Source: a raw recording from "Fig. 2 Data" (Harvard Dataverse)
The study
The paper concerns the maturation time of fluorescent proteins in living cells. In this time-lapse experiment, three bacterial strains (E. coli, inferred) share an agarose microfluidic chip: mut1 and mut2 (inferred GFPmut1 and GFPmut2) and MG (inferred non-fluorescent MG1655 parent).

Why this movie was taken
It is one of 20 tracks the authors cropped from 5 fields, here strain mut2, track 1 of field 4; promoter not recorded. The track is 100 µm long and 1.2 µm deep, with flow gutters at its ends (layout inferred). M9-based medium, logged 34.5 (°C inferred), 40x objective. Top: phase contrast (cells dark). Bottom, same place and time: GFP channel (brighter = more signal, including autofluorescence). 195 frames, one every 3 min (unit inferred), 0 to 582 min after imaging began; 0.099 µm per pixel. No stimulus or medium switch is recorded. Fluorescence is smoothed and background-subtracted per frame; uneven glow can remain. Contrast is fixed, without bleaching correction. Loose cells outside the track may be another strain.

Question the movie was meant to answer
Not stated for this track; it can be watched for how cells in the track grow and divide, and whether GFP signal differs between cells or over time.

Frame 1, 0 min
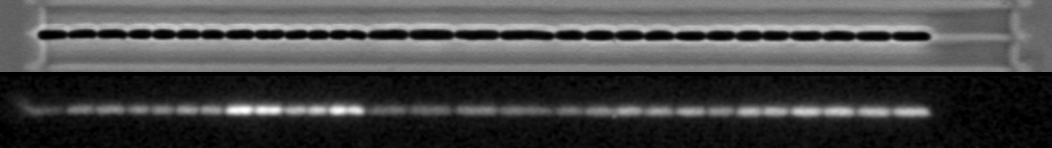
A single file of bacteria, inferred to be E. coli carrying GFPmut2, fills most of a narrow agarose track. Each rod lengthens along its axis, builds a septum at mid-cell and splits into two sisters that stay neighbours, so position in the line partly records ancestry. Growth should push cells toward the open ends, where flow can carry them off. GFPmut2 fluoresces only after folding and oxidising its chromophore, which other work puts at minutes. If the protein is stable, a cell's brightness reflects synthesis and maturation balanced against dilution by growth and partitioning at division. With no switch recorded, the movie probes this balance during undisturbed growth.

At the start, roughly 27 cells lie pole to pole, about 2.5 to 5 µm long, as expected for a population at mixed cell-cycle stages; the longest, near the middle, are probably close to dividing. About 8 µm at one end is still unoccupied, and the close-up there shows only background.

GFP signal already differs severalfold. Two short bright runs abut a dim stretch, while cells toward the empty end are intermediate. Similar brightness in adjacent cells suggests sisters sharing inherited protein, though variable promoter activity could contribute. The cell at the opposite end is nearly dark, and one frame cannot say why.

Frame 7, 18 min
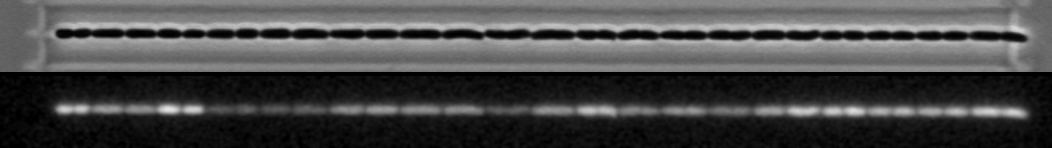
Growth is driving the line out of both ends of the track. The segment from the bright–dim boundary to the once-empty end lengthens about 1.45-fold in 18 min at a steady pace, a doubling time near 33 min. Each cell's elongation adds to its neighbours' displacement, so cells move faster the farther they lie from a near-stationary zone past the middle. The leading cell closes the 8 µm gap, splits into two sisters at about 15 min, then pokes out of the exit. About eight cells leave the opposite end one or two at a time; one is caught detached at 15 min, probably taken by flow.

The long dim cells near the middle divide, as predicted, and their daughters stay dim, while bright cells' descendants stay bright, supporting inheritance. Growth alone would dilute GFPmut2 by about a third, so patches holding roughly their level suggest newly matured protein replaces it.

The nearly dark end cell had left by 3 min; its faint, slanted signal may partly reflect movement between exposures.

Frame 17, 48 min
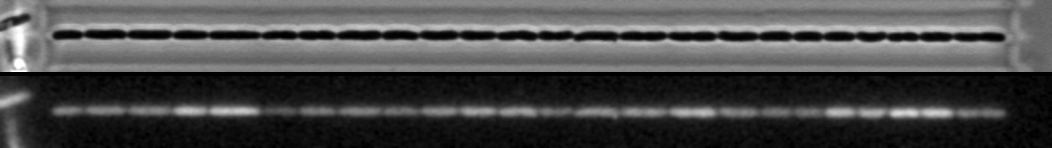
Steady growth keeps turning over the file. The segment from the edge of a dim pair to a bright cluster beyond the near-stationary zone lengthens about 1.87-fold in 30 min, again a doubling time near 33 min. That zone still lies past the middle, so most growth discharges through the farther exit. There the bright pair leaves after 27 min, followed by the whole dim stretch, whose last two cells are caught at the exit, already parted from the file, at 39 min. Expulsion depends on position, and these lineages disappear without visible damage.

Inheritance alone no longer explains brightness. A cell that matched its neighbours at 18 min stands out by 27 min, and both daughters remain brighter at 48 min. Its line nearly doubled in length meanwhile, so mature GFPmut2 must have accumulated faster than dilution, probably through a burst of expression, though faster maturation is not excluded.

The slanted fluorescent cell now in the gutter could be another strain or an expelled cell.

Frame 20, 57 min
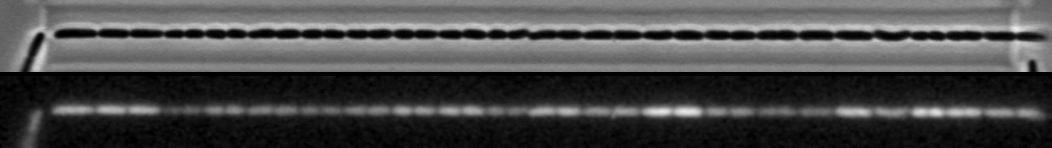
The file keeps renewing itself by growth and division. The stretch between the bright run nearest the faster exit and the bright cluster beyond the near-stationary zone lengthens about 1.19-fold in 9 min, a doubling time near 35 min, so growth has not measurably changed. Three cells leave through the faster exit, one per 3 min, bringing the bright run to the mouth. Its longest member resolves into two equally bright sisters, while the dim cell behind it also splits and its daughters stay dim, again supporting inheritance.

Farther along, a bright cell divides and both sisters look brighter than it did at 48 min. That suggests GFPmut2 synthesis and maturation are outpacing dilution there, though the rise is modest.

At the slower exit, a dim pair pokes out and separates from the file by about 1 µm at 54 min, probably tugged by flow. The pair then holds position and the growing file closes the gap. A dark gutter cell there shows no matching GFP, so it could be the MG parent, or it moved between exposures.

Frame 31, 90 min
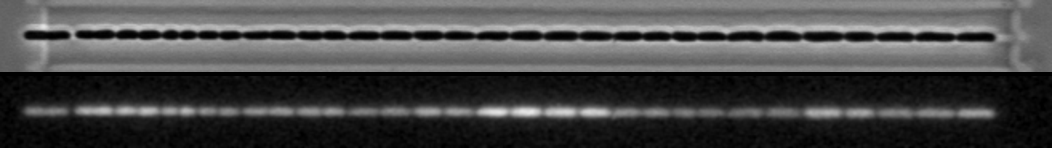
Steady growth keeps renewing the file, but GFPmut2 levels no longer simply follow ancestry. The stretch between a bright pair and the central bright cluster roughly doubles in 33 min, so the pace holds. Outflow through the faster exit removes the bright run and the dim to intermediate cells behind it, about two-fifths of the 57 min file. About one cell per 6 min leaves the slower exit from 72 min.

The brightest central pair divides, and all four daughters stay bright after doubling in total length, so new mature GFPmut2 probably offsets dilution.

Near the stationary zone, brightness ranks reverse. A dim cell divides by about 75 min and its daughters brighten from then on, nearly doubling their signal by 90 min, while the bright cell beside it, toward the slower exit, yields sisters that lose about a third and end dimmer than them. Lineage-specific changes in expression probably explain this, as growth alone would dilute both similarly; maturation differences are not excluded.

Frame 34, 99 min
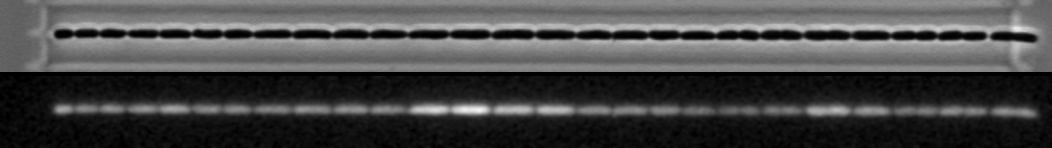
Growth holds its pace while cells near the slower exit enter division together. The stretch between the bright central cluster and the bright cell near the stationary zone lengthens about 1.21-fold in 9 min, a doubling time near 33 min. Some seven cells are lost through the faster exit. None leaves the opposite end, though its last cell moves into the mouth by 99 min.

That last cell shows a mid-cell GFP dip from 93 min, as expected when a constricting septum narrows the cytoplasm. The two cells behind it resolve into sister pairs of similar brightness by 99 min. Their close timing suggests shared cell-cycle age, probably through recent common ancestry. The terminal cell parts slightly from the file, possibly under flow.

The four bright central cells elongate without dividing. The two toward the faster exit stay brightest, while the other two appear to fade modestly, suggesting that GFPmut2 production no longer matches dilution equally in both pairs.

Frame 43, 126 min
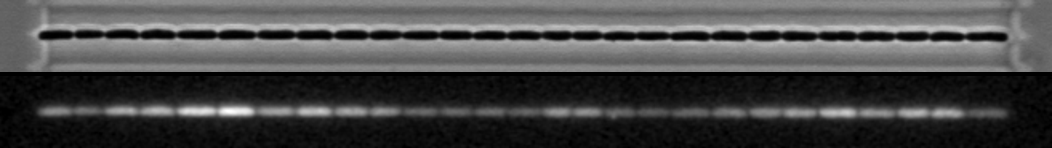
The bright central family divides and begins to fall out of step: common ancestry no longer keeps GFPmut2 levels alike. All four cells have resolved into sister pairs by 114 min, and together the eight daughters elongate about 1.8-fold over 27 min. The brightest cell's daughters stay close to its level, so newly matured protein probably offsets dilution. Its neighbour toward the faster exit leaves daughters that fade to intermediate by 126 min, suggesting production there lags behind growth.

Sisters can also differ. Near the stationary zone, the bright cell divides by about 108 min, and the daughter nearer the slower exit stays dimmer through 126 min. Unequal partitioning or later differences in expression could explain this.

Growth is unchanged, with a doubling time near 32 min. Ten of the eleven cells ahead of the family, with any descendants, leave through the faster exit. At the opposite exit, the constricting terminal cell is gone by 102 min, followed by three more. A fluorescent gutter cell seen there from 114 to 120 min has unknown origin.

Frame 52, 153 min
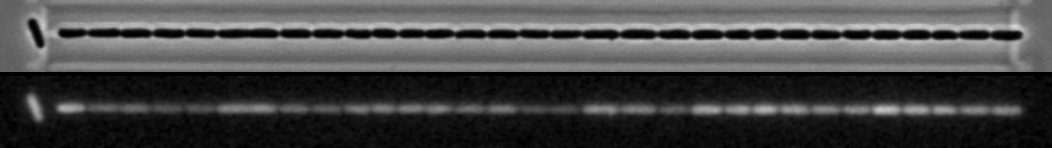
Growth swaps the bright family for a dimmer one. The stretch from the dim cells behind that family to the near-stationary zone lengthens about 1.8-fold in 27 min, a doubling time near 31 min, barely faster than before. All that remains of the eight bright daughters' descendants is one cell at the faster exit; GFPmut2 falls there mainly because dim lineages move in, not because cells fade.

Eight neighbours from that stretch, all undivided at 144 min though one is already notched, are sister pairs by 150–153 min, with one pair still only shallowly constricted. Such close timing suggests shared cell-cycle age, yet their GFP levels differ, so division timing and GFPmut2 content are not tightly linked.

The next cell toward the slower exit divides by 138 min and its daughters brighten, suggesting synthesis and maturation outpace dilution. Its neighbour's sisters diverge after 144 min: one brightens while the other stays dim, favouring different expression over unequal partitioning.

Three cells leave the slower exit. The gutter cell at the faster exit fluoresces, arguing against MG, but could be expelled or another strain.

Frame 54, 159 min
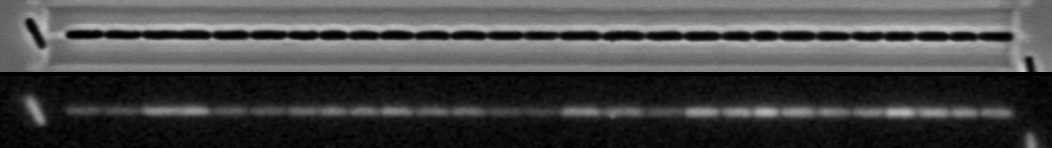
The file is between division waves: its cells keep adding length, but none clearly completes a new division. Growth holds pace, with the stretch from the bright pair near the faster exit to the near-stationary zone lengthening about 1.14-fold in 6 min, a doubling time near 31–33 min. Cell number meanwhile drops from about 31 to 27, entirely through expulsion, and mean length rises from roughly 2.9 to 3.3 µm. Unsynchronised cells would probably have yielded about four divisions, so this pause supports the shared cell-cycle timing inferred from the recent clustered divisions.

The last bright-family cell leaves the faster exit by 156 min and two dim cells follow by 159 min. The bright pair behind them shows only a shallow dip between sisters, so their separation may still be incomplete. One cell leaves the slower exit by 156 min, when a fluorescent cell appears in that gutter, possibly the expelled one.

GFPmut2 differences largely persist, including the dim sister beside the bright cluster, suggesting new mature protein roughly offsets this brief dilution.

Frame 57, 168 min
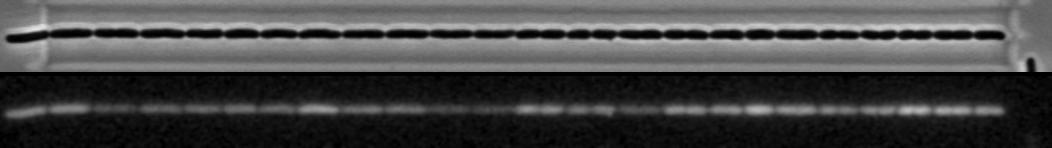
Two sister-like cells end the division pause: the bright pair between the two dim stretches near the stationary zone splits into four by 168 min. They are probably the daughters from the division seen by 138 min, so their cycle lasted about 30 min, close to the growth doubling time. The eight younger pairs toward the faster exit elongate without clearly dividing again, consistent with inherited cycle timing. From the bright leading pair to the near-stationary bright cell, the file lengthens about 1.2-fold in 9 min, keeping a doubling time near 33 min.

The bright leading pair now separates clearly. Two dim cells leave ahead of it, then its first member pokes into the gutter, where the fluorescent cell stationary through 165 min has gone. The slower exit loses one cell by 165 min.

Midway between the faster exit and the newly divided cells, one cell brightens progressively while its likely sister stays intermediate. GFPmut2 synthesis and maturation therefore probably outpace dilution there; unequal partitioning alone would not explain this later rise.

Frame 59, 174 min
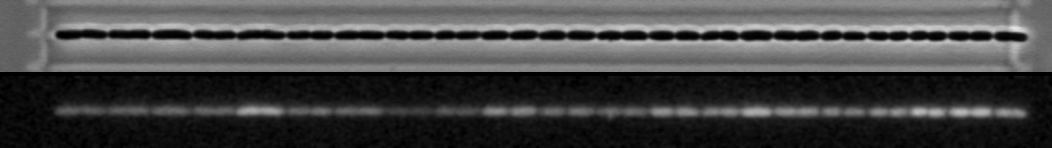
A second division wave begins, this time mainly between the near-stationary bright cell and the slower exit. Four neighbouring rods just behind the terminal cell are notched or barely resolved at 171 min and are sister pairs by 174 min, with GFP dips between sisters of roughly matched brightness. Their close timing again suggests shared cell-cycle age. Several rods toward the faster exit show mid-cell notches, and at least one beside the bright elongating cell looks nearly split, so the eight younger pairs may be starting their next division.

Growth itself is unchanged: the stretch between the two prominent bright cells lengthens about 1.13-fold in 6 min, a doubling time near 34 min. The faster exit loses both bright leading sisters by 171 min and one dim cell by 174 min; the slower exit loses none, though its last cell now pokes out.

The bright elongating cell keeps its level while lengthening, so new mature GFPmut2 probably matches dilution. The dim sister beside the bright cluster may brighten at 174 min, but one frame is weak evidence.

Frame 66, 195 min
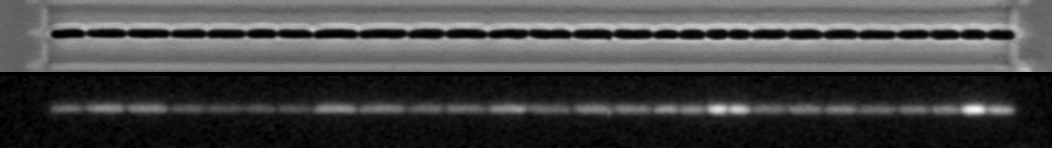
The second division wave finishes and the file returns to mainly elongating, supporting shared cell-cycle timing. By about 180 min most rods toward the faster exit are sister pairs, including the bright elongating cell; few divisions follow, while expulsion cuts cell number from about 36 to 27 by 195 min and mean length rises from roughly 2.6 to 3.3 µm. Growth slows little, if at all: the stretch from the bright pair to the near-stationary bright cell lengthens about 1.5-fold, a doubling time near 35 min.

That near-stationary cell divides by 186 min and both daughters become brighter than it was. Near the slower exit, sisters resolved at 174 min diverge: the one farther from the exit brightens strongly from 186 min while elongating, but its partner does not. New mature GFPmut2 must outpace dilution in the brightening cells, probably through expression bursts, since partitioning alone would not explain a later rise.

The bright sisters leave the faster exit by 192 min; the slower exit loses about three cells.

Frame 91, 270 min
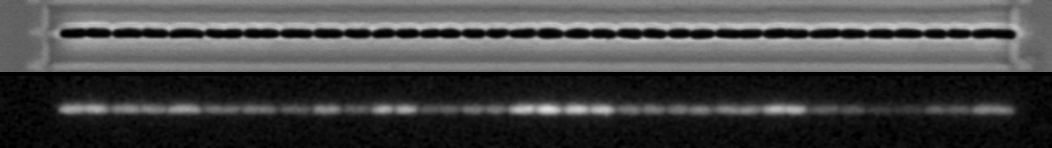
Growth and expulsion have almost replaced the file: its roughly 34 cells descend from only about seven of the 27 present at 195 min, those straddling the near-stationary zone. The bright pair's family lengthens about 4.6-fold in 75 min, a doubling time still near 34 min. Division waves continue. Near the slower exit, long rods at 195, 234 and 258 min are each followed by shorter sister pairs. Between 258 and 270 min about half of the cells that stay in the file divide, with cell number rising from about 26 to 34 despite losses, so shared cell-cycle timing persists.

The pair's GFPmut2 fades through about 234 min, as if dilution outpaced production. One sister's line then brightens into four bright cells by 270 min, while the other's stays intermediate, suggesting a fresh expression burst. The strongly bright cell near the slower exit is gone by 207 min, so its fate is unknown.

A terminal pair detaches there at 246 min, probably pulled by flow. A gutter rod nearby shows faint GFP, but about three times the autofluorescence of MG cells in the same field, so it is more likely a dim fluorescent cell than MG.

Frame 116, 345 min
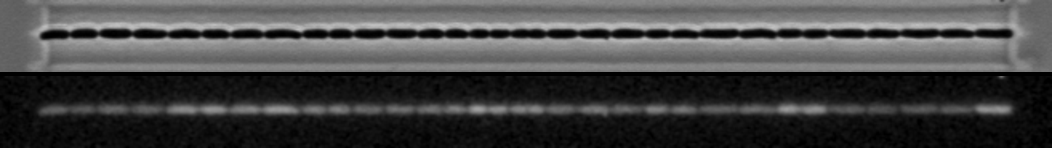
Growth and expulsion replace most of the file again: the cells at 345 min descend from only about nine of those present at 270 min. The stretch from the four bright cells to the bright pair near the slower exit lengthens about 3.1-fold by 321 min, a doubling time near 32 min. The four divide by 306 min, and their two brighter lines divide again by 333 min, so division keeps pace with growth.

The four diverge in GFPmut2: by 306 min two lines stay bright and alternate with two dimmer ones. If neighbours are sisters, expression separated within each pair. In a pair nearer the faster exit, one cell brightens strongly while elongating through 294 min as its partner stays intermediate; new mature protein outpaces dilution, probably through an expression burst.

The burst cell leaves by 306 min and one bright line by 345 min, while the other fades. Contrast within the file therefore falls, though bleaching may contribute to dimming. Near the slower exit, a gutter rod almost without GFP fits MG; the fluorescent one at 333 min may be an expelled cell.

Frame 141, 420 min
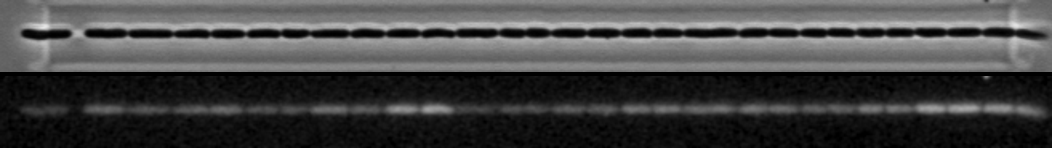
The file has again been almost wholly renewed: its roughly 30 cells at 420 min probably descend from about six present at 345 min, near the stationary zone. Growth holds its pace; the stretch from the bright middle cell to a bright one near the slower exit lengthens about 1.7-fold from 396 to 420 min, a doubling time near 30 min. Many long rods present at 357 and 408 min are sister pairs 12 min later, so shared cell-cycle timing persists.

A dim cell near the stationary zone divides by about 375 min, giving equally dim daughters. From about 381 min one daughter brightens, more than doubling its signal by 396 min while elongating, but its sister fades further; the bright one divides by 408 min and passes its signal to both daughters. A difference that arises only after equal partitioning favours a new expression burst. Bleaching cannot explain such a rise, though it may add to the wider fading of the file.

Near the slower exit, the bright pair fades to intermediate by 369 min, then its likely descendants diverge. The brightest leaves by 408 min. At the faster exit, a dim pair has detached, probably pulled by flow.

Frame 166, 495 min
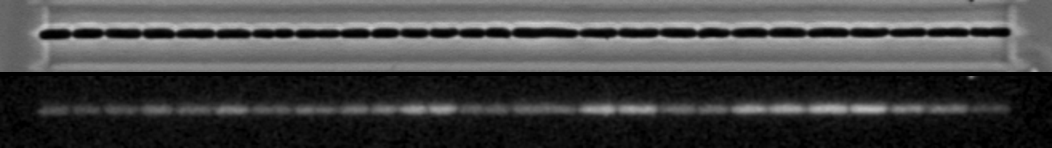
Another GFPmut2 burst reshapes the file while growth continues. Its cells at 495 min probably descend from about six at 420 min. Near the stationary zone, two neighbours match at 432 min; the one nearer the slower exit then brightens, divides by 456 min, and both daughters stay very bright through 471 min while elongating. They are four cells by 483 min, when the signal drops, more in one pair, suggesting that production has fallen behind dilution. The family lengthens about 2.3-fold from 456 to 495 min, a doubling time near 32 min.

The other neighbour's daughters also diverge: one line is a clearly bright pair by 495 min, while the other stays dim. This again favours independent expression changes over partitioning.

Most rods here divide between 471 and 483 min, but one dim cell reaches about 6.5 µm without a resolved septum. Born near 450 min, it has so far elongated almost normally, so it is division rather than growth that fails, and cycle timing is not perfectly shared.

The previous bright pair's line has probably left the faster exit by 456 min. A gutter rod at the slower exit shows only faint signal at 483 min, though above the MG level, so a dim fluorescent cell is more likely.

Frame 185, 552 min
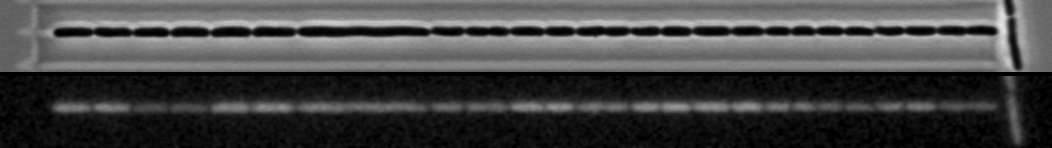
The dim, undivided 6.5 µm rod beside the bright pair has become a filament: it keeps elongating, reaching about 13 µm by 552 min without a resolved septum. Its growth is also impaired, taking the full 57 min to double and slowest from about 510 to 545 min, while the two dim cells beside it toward the faster exit give lines that lengthen about 3.1-fold, a doubling time near 35 min. Since its neighbours grow normally in the same medium, the defect is probably internal, perhaps DNA damage blocking septation, though nothing here reports on that.

Those two dim neighbours diverge in GFPmut2. The one next to the filament brightens from about 513 min and divides by 534 min, and both daughters stay bright; the other line divides but stays dim, again favouring an expression burst. The filament itself stays dim to intermediate.

The bright pair yields four cells by 513 min. Three of the former burst family's four lines leave through the slower exit; the fourth has become the last four cells in the file by 552 min, faded to less than half its peak level, as expected if dilution outpaces production. Rods now in that gutter fluoresce, arguing against MG.

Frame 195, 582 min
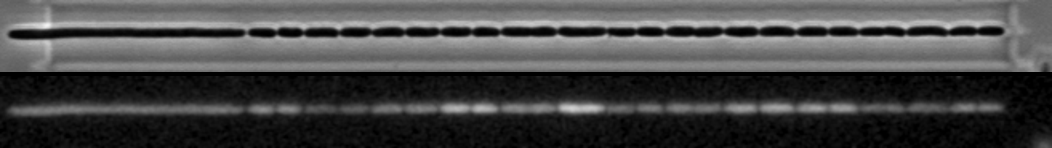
The filament continues to grow without dividing, and its elongation has largely recovered: it goes from about 13 to 23 µm with no resolved septum and no persistent GFP dip. It lengthens about 1.8-fold in 30 min, nearly matching the normal cells behind it, so the growth defect noted at 552 min was temporary while the septation block persists. In other E. coli, SOS-induced SulA can block FtsZ this way, but this cause is only a guess here. The filament's roughly steady GFPmut2 level implies that total mature protein grows with its volume.

All six cells between the filament and the faster exit, with their descendants, are expelled, and by 582 min the filament's tip projects into the gutter.

Behind it, expression bursts continue. One cell brightens, divides by 573 min and passes its signal to both daughters. Another brightens strongly from about 564 min while elongating, though its adjacent line, its sister, stays intermediate. A neighbour toward the slower exit fades and divides, as if production lags dilution.

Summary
The file behaves as a self-renewing line of E. coli. Rods elongate, divide into neighbouring sisters and push one another out of both exits, so only cells near an off-centre stationary zone leave lasting descendants. Most of the roughly 27 founders' lineages are lost, and the file is largely replaced from about seven cells after 195 min, nine after 270 min and six after 345 and 420 min. Doubling time stays near 30–35 min throughout, and divisions come in waves (for example 150–153, 171–180 and 258–270 min) that recur about every 33 min.

GFPmut2 level depends on inheritance, dilution by growth and supply of newly matured protein. Sisters begin alike, so bright families form, such as the central one at 90–126 min. Lineages later brighten or fade independently, with strong rises near 186, 294, 396 and 435–460 min and after 564 min. One dim cell misses the division its neighbours make near 480 min, grows slowly from about 510 to 550 min, then elongates almost normally to about 23 µm by 582 min.

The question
The movie answers clearly how cells grow and divide, and whether GFP signal differs. Growth is steady, division occurs at mid-cell, and the file is continually expelled (0–18 and 90–99 min), with one filament as the exception (495–582 min). GFPmut2 differs severalfold between cells at 0, 90 and 582 min, and changes within lineages (186–195, 384–408 and 432–483 min). Even dim cells stay above the autofluorescence of MG cells in the same field, so the differences are in GFP.

It only partly explains why. Sisters diverging after division favour changing expression, but promoter, synthesis and maturation cannot be separated. Average signal also falls by over a third by about 400 min, here and in a neighbouring mut2 track, so bleaching or another shared drift could contribute to fading. Maturation time itself is not measured, because protein synthesis is never blocked.

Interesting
First, the dim rod filaments while its neighbours divide; division fails before its growth slows, and growth then recovers. This could reflect DNA damage and an SOS division block, or another septation fault. The filament is certain; its cause is a guess. An SOS reporter, a DNA stain and labelled FtsZ, with a sulA mutant for comparison, would test it.

Second, one sister often brightens while the other does not. Other E. coli sisters also match in fluorescence at birth and diverge within two cell cycles (PMC7932692). Bursts of transcription are likely, with moderate confidence; plasmid copy number, if the gene is plasmid-borne, is an alternative. A chromosomal reporter beside a second colour from a constitutive promoter, with mRNA counting, would separate these. Blocking translation would show how much brightening is only delayed maturation.

Third, neighbours divide in waves despite differing GFPmut2. Shared ancestry probably keeps their cycles aligned, because expulsion leaves few founders; sister E. coli elsewhere keep similar cycle times for several generations (PMC7932692). Two other tracks in this field show waves of similar period but out of step with these, which argues against a shared medium or imaging effect; confidence is moderate. Full lineage trees, asking whether division timing follows kinship more than position within a track, would test this against a local effect.

